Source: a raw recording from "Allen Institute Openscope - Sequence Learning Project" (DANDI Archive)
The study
Head-fixed mice on a running wheel passively watch three 2 s natural movie clips (A, B, C) while four visual cortical areas are imaged at two depths each. Random-order sessions precede and follow training on the fixed sequence A-B-C. It asks whether cortical neurons come to predict a learned sequence.

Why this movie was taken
One recording of many, from a random-order session with no earlier training on record. Awake female mouse 686385, 157 days old; primary visual cortex, 175 µm deep, 53 min into the session. GCaMP6f in upper-layer excitatory neurons (Cux2-CreERT2;Camk2a-tTA;Ai93) brightens when a cell fires. Left: fluorescence, fixed contrast. Right: same field as dF/F against each pixel's median in this clip, 0% black to 59% white; flickering speckle is noise. 142 frames over 59.25 s (about 0.42 s apart), each averaging 4 raw frames; motion-corrected, smoothed; 1.2 µm pixels. Onsets (s): A 14.8, 16.8, 22.8, 26.8, 30.8, 42.9, 46.9, 52.9, 54.9; B 2.8, 12.8, 18.8, 20.8, 34.8, 38.8, 44.9, 48.9, 56.9; C -1.2, 4.8, 8.8, 28.8, 40.8, 58.9; grey screen 0.8, 6.8, 10.8, 24.8, 32.8, 36.8, 50.9. Mean running speed 0 cm/s, except 1 at 48-51 s. The clip was not chosen for content.

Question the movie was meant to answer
Which cells, if any, change brightness, when, and is there any relation to the clips or grey screen?

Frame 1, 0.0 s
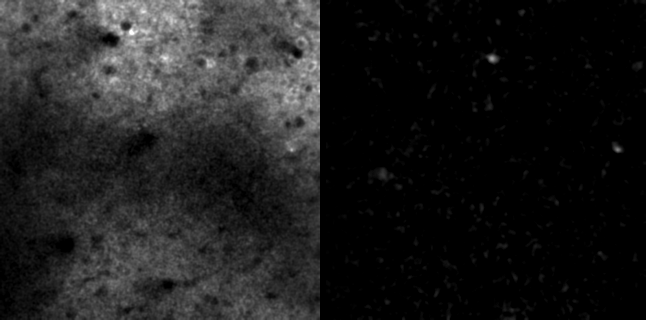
This is a sheet of layer 2/3 in primary visual cortex, where excitatory neurons receive visual drive from layer 4 along with input from neighbouring neurons and higher areas. When one fires, calcium enters through voltage-gated channels and binds GCaMP6f, which brightens quickly and fades over several hundred milliseconds, so each flash is a smeared report of recent spikes. In other work, upper-layer neurons fire sparsely, each preferring particular image features. The experiment asks which cells respond to clips A, B and C or to grey, before any sequence has been learned.

At this moment, 1.2 s into clip C with the mouse still, the population is mostly quiet. One cell-body-sized spot in the upper field is clearly above its own median, and a smaller one near the right edge is also raised, probably a second soma or a dendrite cut by the plane. A weak, diffuse patch on the left could be neuropil or an out-of-focus cell. The resting glow comes largely from fine dendrites and axons; the round gaps are probably vessels or unlabelled somata, and the broad dim band is probably shadowed by surface vessels, so activity there may be under-detected. One frame cannot show whether clip C drove either active spot.

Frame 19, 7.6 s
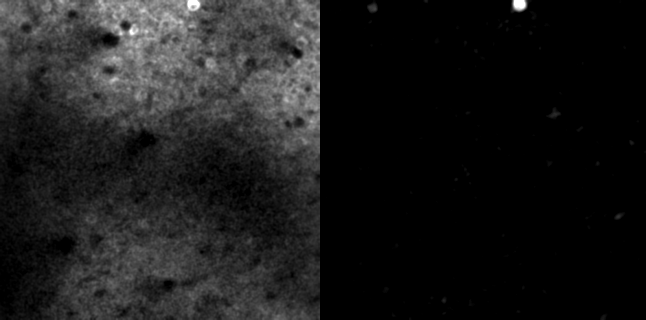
Small, different sets of neurons are firing in the clips and in grey, as sparse layer 2/3 coding would predict. The upper-field cell flagged at 0.0 s, late in clip C, is quiet through grey and B, then flashes far more strongly at 6.3 s, 1.5 s into the next C. A weak spot below it and the right-edge spot return too, so a feature late in C probably drives them. A bright point beside the right-edge spot at 5.0 s comes only 0.2 s into C, so B may have contributed.

Other cells take over as C gives way to grey. An upper-left cell is intense at 0.8 s and again at 6.7-7.1 s, straddling both switches, so late C or its offset probably drives it. A top-edge soma, ring-shaped because GCaMP is largely excluded from the nucleus, is raised from 1.7 s in the first grey and brightest now, 0.8 s into the second. A compact point, perhaps a dendrite in cross-section, joins it only in the first. Each grey followed C, so these could be offset responses or responses to grey itself.

B recruits its own brief set: at 4.6 s, 1.8 s in, one upper and two lower-field somata flash together, then are lost by 5.0 s. The background has by then begun to fall after rising field-wide earlier in B, probably through shared neuropil input. Two repeats remain suggestive.

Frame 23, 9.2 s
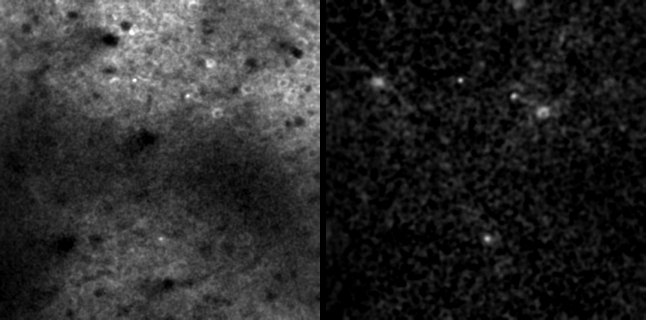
The neurons active in grey are falling silent as clip C begins, and a different set is appearing. The top-edge soma strengthens from 7.6 s, staying intense at 8.0-8.4 s. That outlasts one brief GCaMP6f transient, so it probably fired repeatedly. At 8.0 s a process running from it also lights up, probably a dendrite filled with calcium by back-propagating spikes. It fades at 8.8 s, as C starts, and is near baseline by 9.2 s. Such prolonged firing favours a response to grey itself over a brief offset response to C, but does not settle it.

A compact spot mid-right peaks at 8.4 s, still in grey, then fades. By 9.2 s, 0.4 s into C, its neighbour, a ring-shaped soma, is raised, with three small points that could be dendrite cross-sections and an upper-left patch crossed by thin processes.

The neuropil starts recovering before C and rises further after onset, so screen light or clip drive alone cannot explain it.

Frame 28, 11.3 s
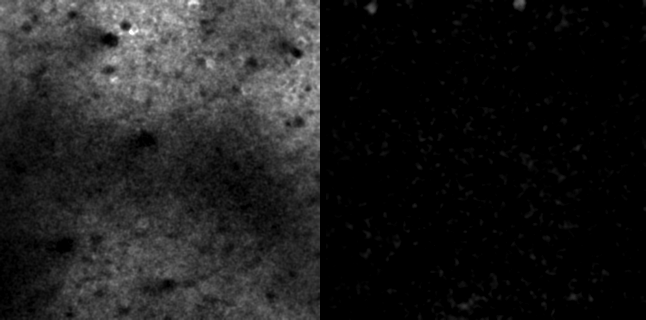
The clip-C ensemble has returned for a third time, and it hands over to the grey-period cells as the clip ends. The upper-field cell fires at 10.1-10.5 s, 1.3-1.7 s into C, the same phase as at 0.0 and 6.3 s, with the right-edge spot active alongside it. Three repeats make a time-locked late-C feature the likely drive. Earlier in C, the ring-shaped soma fades by 9.7 s while other cells rise weakly, so different neurons probably follow different moments of the clip.

An upper-left cell, probably the one seen early in the previous greys, flashes intensely at 10.9 s, only 0.1 s into grey, then collapses by 11.3 s. That timing suggests late-C or offset drive and a short burst. The top-edge soma now rises in its third grey, but every grey has still followed C.

By 11.3 s the background has fallen across the field, as in earlier grey: probably reduced shared neuropil input, though screen light or focus could add to it.

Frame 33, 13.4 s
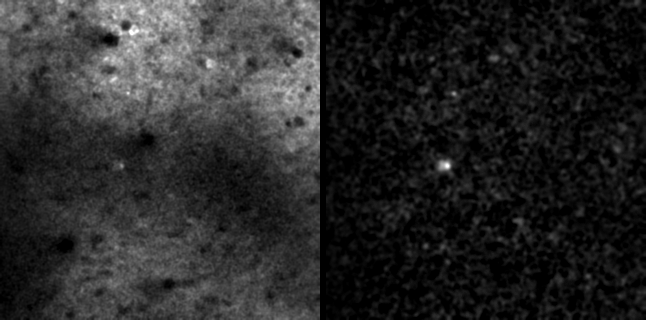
The grey-period response runs its course before the next clip arrives, then a different cell fires in B. The top-edge soma peaks at 11.8-12.2 s, 1.0-1.4 s into its third grey, but has largely dimmed by 12.6 s, just before B starts. B therefore did not end the response; its spiking probably stopped through adaptation, inhibition or fading drive. A delayed response to grey or to C's offset still fits, since C came first again.

Late in this grey, other elements join briefly. Two compact spots below that soma light up together at 12.2 s, probably small somata or dendrites in cross-section, and a ring-shaped left-edge soma follows at 12.6 s. All are weak or gone by 13.0 s.

At 13.4 s, 0.6 s into B, a mid-left cell flashes alone. It did not stand out in the first B, so its drive is either unreliable or spontaneous. The neuropil edges up during late grey and rises further in B, again suggesting shared input that does not depend solely on the clip.

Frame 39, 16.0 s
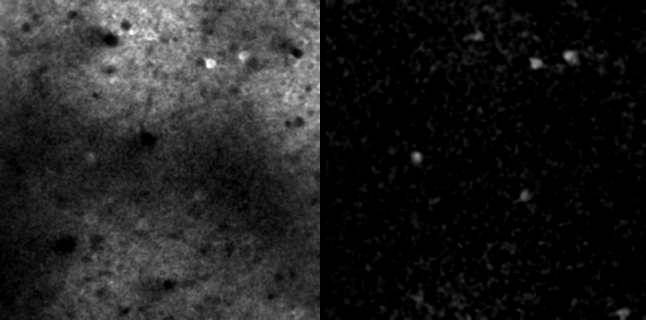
Clip A, seen here for the first time, recruits a relay of neurons, each probably driven by a different moment of the clip. At 15.1 s, 0.3 s in, a left-side cell flashes and a lower-left soma begins to rise; so soon after the switch, late B could still contribute. By 15.5 s the left-side cell has faded, the lower-left soma is stronger, and a mid-left cell peaks with two weaker cells in the lower half. By 16.0 s the lower-left soma is silent, the mid-left cell is decaying, and two upper-right somata have taken over.

The B-period cell collapsed by 13.9 s, consistent with a brief burst; the mid-left A cell is a separate neighbour. Late B briefly adds a few others at 14.3 s, 1.5 s in, including a cell cut by the top edge.

The neuropil stays high until 14.3 s, falls around the switch, rebounds slightly at 15.1 s, then declines as these somata fire. Shared input and sparse somatic spiking are therefore at least partly separable. A's immediate repeat will test whether this order is reliable.

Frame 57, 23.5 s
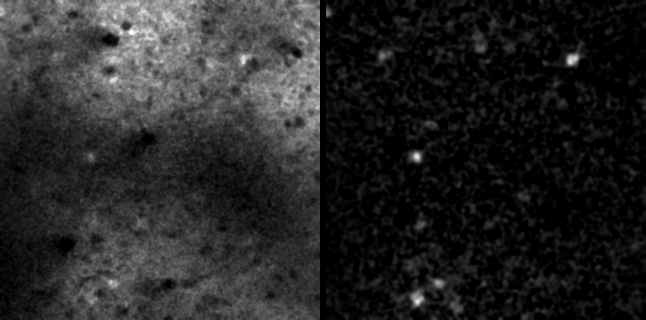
Clip A is drawing the same sparse ensemble on each repeat, so the relay seen at 16.0 s is probably stimulus-locked. One upper-right soma ends the first A with its strongest burst, at 16.4 s, when the other has gone. In the immediate repeat the left-side and lower-left somata fire together at 17.2 s, 0.4 s in; by 17.6 s the mid-left cell and the same upper-right soma have joined, and by 18.5 s nearly all are silent. By 23.5 s, 0.7 s into the third A, the lower-left, mid-left and upper-right somata fire again without the left-side cell. A preceding B is therefore not required, since the second A followed A.

The upper-right soma has a thin process, probably a dendrite, lit beside it at 23.5 s. It was already faintly raised at 22.3 s, in late B, so A may not be its only drive.

B recruits a central spot and a right-edge soma at 19.8 s, 1.0 s in, but neither returns in the next B. The cell cut by the top edge is more consistent: it fires at 22.3 s, 1.5 s into B, the phase at which it fired at 14.3 s.

The neuropil is low at 18.5 and 21.0 s but raised at 19.8 and 22.3 s, so it probably follows a phase of B. It stays raised at 23.5 s: A's cells fire against high or low background.

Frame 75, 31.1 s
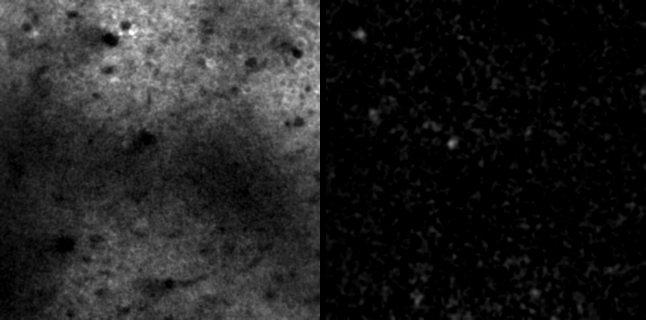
The top-edge soma is now linked to grey itself, or to the end of a clip, rather than to C alone. It is already intense at 25.6 s, 0.8 s into the first grey seen to follow A, remains so at 26.1 s, and is silent by 27.3 s, once A has begun. This weakens the C-offset explanation. Grey could drive it directly, or through rebound as clip-evoked inhibition lifts.

Clip A's ensemble returns less strongly but in order. At 27.3 s, 0.5 s in, the lower-left soma is weakly raised and the mid-left cell barely so, while an upper-field ring-shaped soma stands out; the strongest upper-right soma of earlier As follows at 27.7-28.1 s. Their drive is therefore reliable in timing but variable in size. At 31.1 s, 0.3 s into the next A, the lower-left soma is faintly rising with the left-side cell, as at 15.1 s, now after C.

Clip C again drives its upper-field cell, intense at 30.3 s, 1.5 s in, in the fourth C seen. This C followed A, the earlier ones B and grey, so the preceding stimulus matters little. The other upper-right soma from 16.0 s is also raised at 29.0-30.3 s, so it may serve both clips. The upper-left cell that fired at C's earlier ends stays silent; the one raised at 29.8 and 31.1 s lies about 30 µm away. Neuropil is raised at 27.3 s but low by 28.6 s, late in A, as at 18.5 s.

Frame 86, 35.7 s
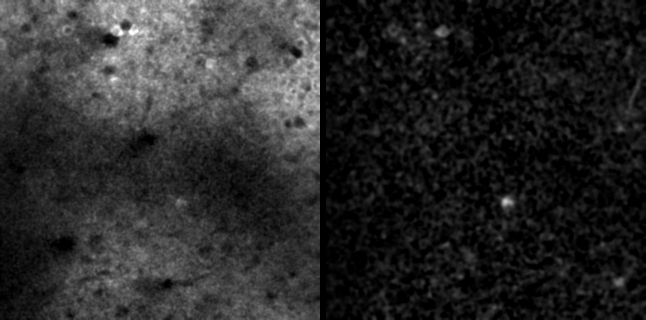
The top-edge soma fails in this grey period, so neither grey nor the end of a clip drives it reliably. It is not raised at 33.6 or 34.0 s, 0.8 and 1.2 s into grey, close to its earlier peak phase, although A came first as it did before the 26.1 s response. Background excitation, inhibition or arousal may gate it. Instead, a ring-shaped soma near the left edge, distinct from the one active at 12.6 s, flashes alone at 34.0 s and is gone by 34.9 s, consistent with a short burst; a lower-left spot follows briefly at 34.4 s.

Clip A's relay keeps its schedule but is weak and short: at 31.5 s, 0.7 s in, the lower-left soma is clearly raised, with the mid-left cell and an upper-right soma weaker. By 31.9 s only a faint mid-left cell is left.

B recruits a central cell at 35.7 s, 0.9 s in. It lies just over 10 µm from the central spot of 19.8 s, so the two are probably neighbouring neurons rather than one unreliable cell. An upper-left soma and a right-edge process, probably a dendrite, are weakly raised. Neuropil climbs from very low at 33.6 s to raised field-wide now, supporting shared input in B.

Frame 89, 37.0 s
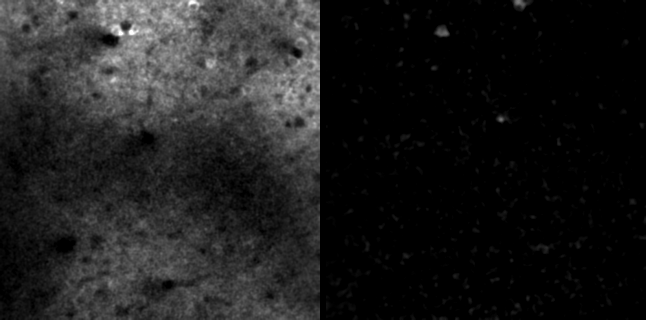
As B ends, one upper-left neuron fires a strong, short burst. Only weakly raised at 35.7 s and not evident at 36.1 s, it is intense at 36.6 s, 1.8 s into B, and already much dimmer at 37.0 s. It is the upper cell that flashed at the same phase of the first B, at 4.6 s, so a late-B feature probably drives it, though the Bs between drew little from it. A branched process and a small spot below it light up at 36.6 s and are gone by 37.0 s, perhaps its dendrites or those of another cell. The central B cell fades by 36.1 s as a right-side spot flashes briefly, so activity passes between cells within the clip.

The top-edge soma is raised again at 37.0 s, 0.2 s into the first grey to follow B. It has now risen after C, A and B, which favours grey or clip offset over any one clip, despite its failure at 33-34 s; late-B drive remains possible.

The background drops abruptly at the switch. The fall grows with each region's resting fluorescence and is mostly shallower in vessels, so a waning GCaMP signal from neuropil explains it better than stray screen light; a small focus shift is not excluded.

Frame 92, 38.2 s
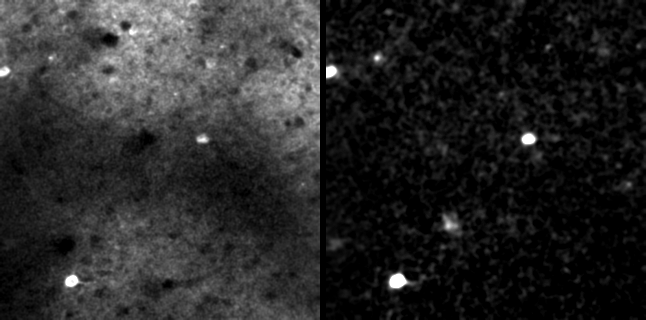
Grey now hands activity from an early responder to a later group. The top-edge soma, just rising at 37.0 s, is intense at 37.4 s, 0.6 s into grey, with a faint process probably belonging to its dendrite; it dims by 37.8 s and is quiet by 38.2 s. Growth within grey after B favours grey or clip-offset drive over late B.

A soma at the left edge begins rising at 37.8 s and is intense at 38.2 s, 1.4 s in. It lies apart from the cells active near this edge at 12.6 and 34.0 s, so three different neurons have fired there late in grey. Two other somata flash abruptly at 38.2 s, one central-right and one lower-left with a short lit process. The latter sits about 33 µm from clip A's lower-left cell and is a different neuron; it was also raised more weakly at 26.5 s, 1.7 s into the grey after A, so it may follow time since clip offset.

Neuropil recovers with them before B, so a screen change cannot explain it; shared excitation probably contributes.

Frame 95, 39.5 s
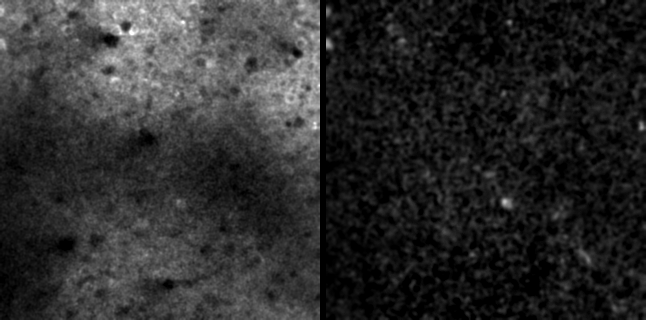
The late-grey burst ends before B can be blamed, and B then begins building its own weak response. The lower-left and central-right somata are already dimming at 38.7 s, about 0.1 s before onset. The central-right cell is gone by 39.1 s, while the lower-left cell, now ring-shaped, is still faint then and lost by 39.5 s. Such decay fits GCaMP6f clearing after short bursts. The left-edge soma also dims, and a diffuse patch between the bright somata, perhaps an out-of-focus cell, fades later, by 39.1 s.

A lower-right soma is raised only at 39.1 s. By 39.5 s, 0.7 s into B, the central cell of 35.7 s is raised again at a similar phase, which supports a B feature as its drive. A right-edge spot is weakly raised too, but it is not the soma that fired there at 19.8 s.

Neuropil falls again by 38.7 s, so its late-grey recovery was brief. It stays low at 39.1 s and rises field-wide by 39.5 s, as in earlier Bs: probably delayed shared input.

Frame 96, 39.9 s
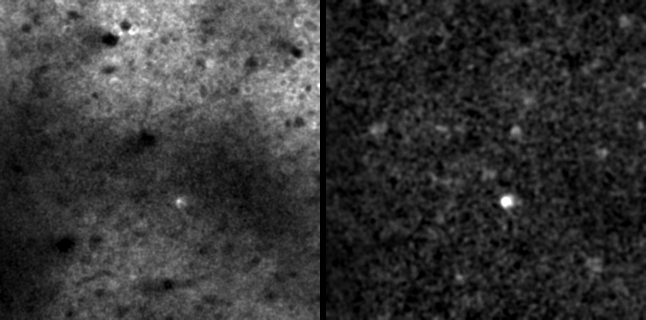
The central neuron now fires hard at the phase of B where it was expected. Raised at 39.5 s, it is intense at 39.9 s, 1.1 s into the clip, and stands out even in the raw fluorescence. GCaMP6f rises within roughly 100 ms, so growth across two frames suggests that more spikes were added, not that the indicator was slow. It is the cell active at 35.7 s, so it has fired about 1 s into two Bs in a row, after an A and now after grey. That makes a feature of B its likely drive, but with a gain that varies: it was silent in the four Bs before, when a neighbour fired at 19.8 s instead.

The right-edge spot fades as the central cell peaks, so the two are not tightly coupled. A lower-right process is lost, while an upper-central soma and a mid-right spot rise weakly, perhaps driven by later features. Neuropil rises further field-wide, consistent with shared input building during B, but this soma's far larger change is its own firing.

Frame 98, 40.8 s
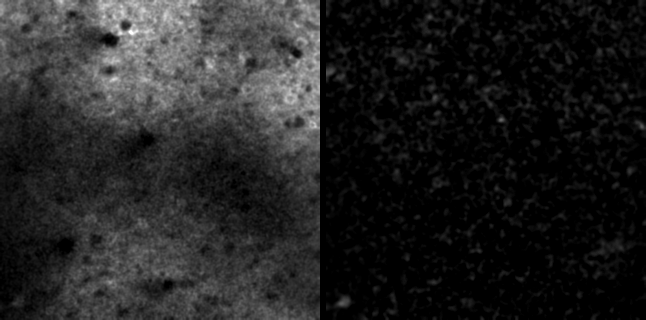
Activity passes to another set of neurons late in B, then nearly all of it clears by the switch to C. At 40.3 s, 1.5 s into B, two neighbouring upper-right somata fire strongly together, with weaker upper-field cells and a lower-right process. The central cell is already fading, so these cells probably follow a later feature of B. One of the pair is the strongest upper-right soma of A's relay, also faintly raised 1.5 s into B at 22.3 s, so it probably answers features of both clips. The cell cut by the top edge fires too, at the phase where it fired at 14.3 and 22.3 s and more weakly at 36.1 s, which makes it the most repeatable B cell so far.

By 40.8 s, at C's onset, the pair and the central cell are lost. Only a lower-left spot is clearly raised, too early for C to have driven it. The neuropil eases by 40.3 s, then drops steeply field-wide, as at B's end at 37.0 s. The loss again grows with resting fluorescence and is smaller in vessels, so shared input probably wanes late in B and GCaMP6f clears with it, though a small focus shift cannot be excluded.

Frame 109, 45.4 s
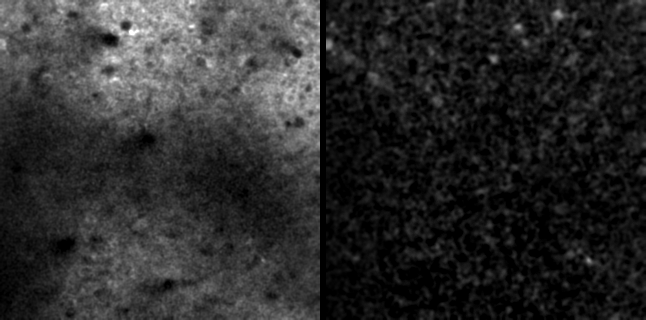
Clip C's best-timed neuron fires again, and A's ensemble then follows more strongly than in its last two repeats. The upper-field cell is silent 0.8 s into C, intense at 42.4 s, 1.6 s in, and almost gone by 42.9 s: a short burst. The right-edge spot accompanies it, as before, which strengthens the case for a late-C feature. The upper-left cell of 10.9 s flashes at 42.9 s, just as A begins. It has now fired about 2 s after C's onset four times, here without grey, so late C or its end is the likely drive.

A's lower-left cell peaks at 43.3 s. By 43.7 s, 0.8 s into A, its strongest upper-right soma fires hard with branching processes, probably dendrites, alongside a lower-right soma, while the lower-left and mid-left cells are weaker. This happens over very low neuropil, so firing here needs little shared input. At 44.1 s, 1.2 s in, a soma in the lower-right corner flashes, and most cells have faded by 44.5 s.

At 45.4 s, 0.5 s into B, neuropil rises again and several upper somata are weakly raised, including the C cell, whose preference may not be exclusive.

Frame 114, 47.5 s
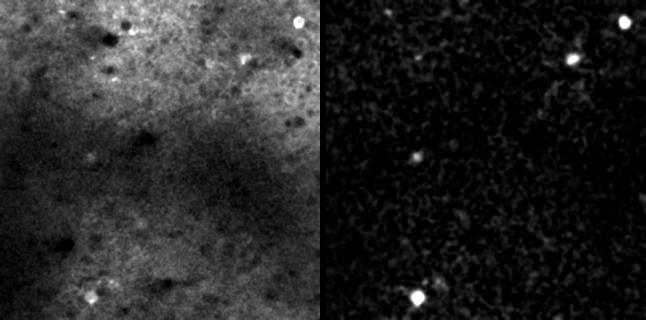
Clip A's ensemble now returns strongly after B has run its own relay. In B, a right-edge soma is intense by 45.8 s. An upper-right corner soma joins it at 46.2 s, 1.3 s in, with a left-of-centre cell. The cell cut by the top edge also fires strongly then, at its usual phase of B, as does the upper-right soma that A and B share. Most fade by 46.6 s.

The corner soma then rebrightens at 47.1 s, 0.2 s into A, which slow GCaMP6f decay cannot explain: it must have fired again, driven by late B or early A, and it stays intense at 47.5 s. An upper-central soma flashes only at 47.1 s.

By 47.5 s, 0.6 s into A, the lower-left soma is intense and the mid-left cell moderately raised, at their usual phase. The lower-left soma was already faintly raised in late B, so A is a strong but perhaps not exclusive drive. The shared upper-right soma fires again with faint processes below it, probably its dendrites.

Neuropil outlasts the switch, then drops by 47.5 s, favouring waning input over screen light alone.

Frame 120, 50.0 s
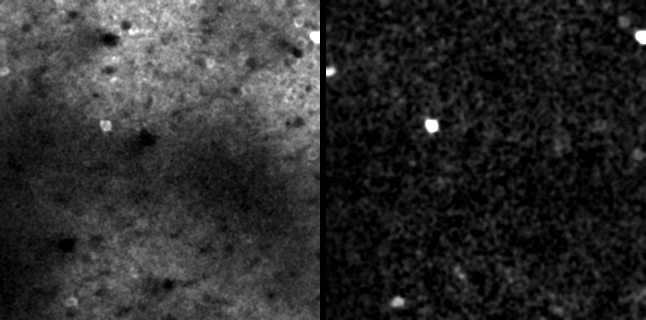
Clip A's relay finishes on schedule, the population falls silent, and B then recruits a strong ensemble of its own. At 47.9 s, 1.0 s into A, the upper-right soma is joined by a neighbour, the pair seen 1.2 s into the first A, while the lower-left soma fades. By 48.3 s nearly all are dark over very low neuropil, matching A's earlier quiet late phase.

In B, the right-edge soma is intense by 49.6 s, 0.7 s in, with the corner soma raised beside it. Both fired in the previous B, making B the corner soma's likelier drive; the right-edge soma had been silent in the six Bs before that. By 50.0 s the corner soma dims, while the left-of-centre soma, raised at the same phase of the last B, flashes abruptly, now far stronger. The left-edge soma of the 38.2 s grey joins, so grey is not its only setting. The weaker lower-left soma is a neighbour of A's cell. A weak spot at 49.6 s sits where the mid-left B cell fired at 13.4 s, at the same phase; the central cell of 39.9 s does not respond.

Neuropil again rises during B. Slight running coincides and, in other work, raises visual gain [PMC5030095], so it may contribute.

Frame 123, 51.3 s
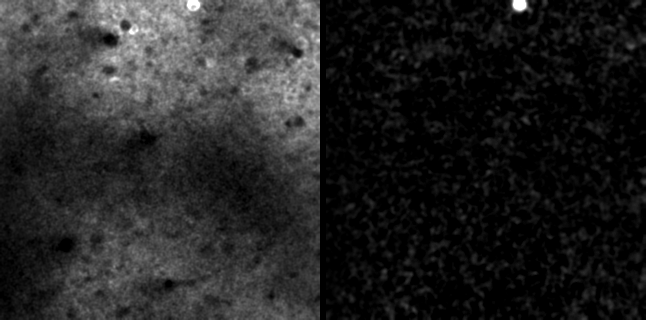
B's ensemble runs down through its own late cells, and grey's most consistent responder then fires alone. The right-edge soma has nearly cleared by 50.4 s, while the left-of-centre soma stays intense before fading by 50.8 s, consistent with a short burst. At 50.4 s, 1.5 s into B, the cell cut by the top edge fires at its usual phase and the corner soma rebrightens, so the latter must have spiked again. By 50.8 s it is lost, and a neighbour with a few small spots, perhaps dendrites, is weakly raised.

The top-edge soma is silent at 50.8 s, just before the switch, but intense at 51.3 s, 0.4 s into grey. That absence weakens the late-B explanation left open at 37.0 s. It again rises early after B, as at 37.4 s, but it was intense by 0.8 s into grey after C and A, so a gap of one or two frames is too small to show that the preceding clip sets its latency.

The neuropil falls as this soma fires, less deeply than in earlier greys, so its spiking does not depend on rising shared input.

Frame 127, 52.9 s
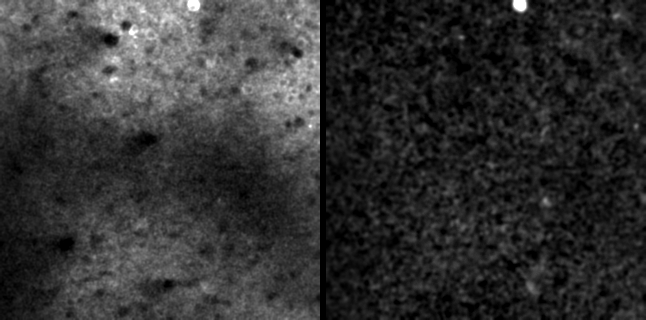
The top-edge soma now fires through the whole grey period, its longest response in the clip. It is intense at 51.3 s, spreads into a faint process below at 51.7 s, probably its dendrite, and is still intense at 52.9 s as A begins. A single GCaMP6f transient would have faded, so it must have kept spiking. After the previous B it had dimmed within 1 s of grey, so the preceding clip does not fix the response's duration. Arousal outlasting the slight running may have prolonged firing, but this is a guess.

Other cells fire only briefly. A compact lower-field soma flashes at 52.1 s, 1.2 s into grey, and fades by 52.9 s; a far upper-right spot with a thin process peaks alongside it. The left-edge soma of 38.2 s does not stand out; having fired in the last B instead, it is not a dependable grey responder.

Neuropil recovers field-wide by 52.9 s, too early for A's drive to explain, as in earlier late greys.

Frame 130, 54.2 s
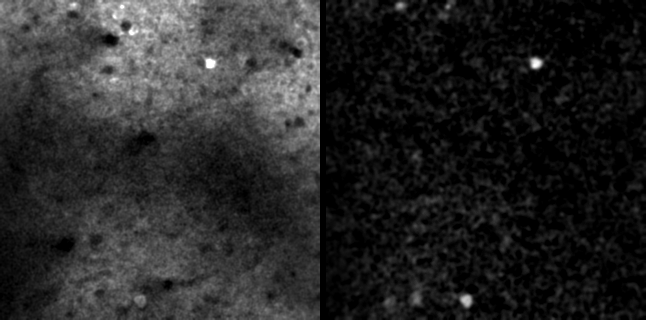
Clip A's relay returns on schedule, now after a grey period in which the top-edge soma kept firing almost to the switch. That soma falls to a faint signal by 53.4 s and is gone by 53.8 s, so its spiking probably stopped close to A's onset, perhaps through clip-evoked inhibition or because the burst had run out.

At 53.4 s, 0.5 s into A, the lower-left soma is already intense, with the mid-left cell, a lower-right soma and some upper-left cells weaker. This phase now recurs after grey, B, C and A itself, which points to an early feature of A rather than the preceding clip. The lower-left soma stays bright at 53.8 s as a ring-shaped soma right of centre flashes, the same one raised at 15.5 and 27.7 s in earlier As; then both fade. By 54.2 s an upper-right soma, faint one frame earlier, is intense. It is one of the pair seen at this stage of A at 16.0 and 47.9 s. A soma about 60 µm from the lower-left cell also flashes abruptly, at the site that flashed in late B at 4.6 s.

Neuropil falls steeply as these late cells fire, so their drive is probably specific rather than shared.

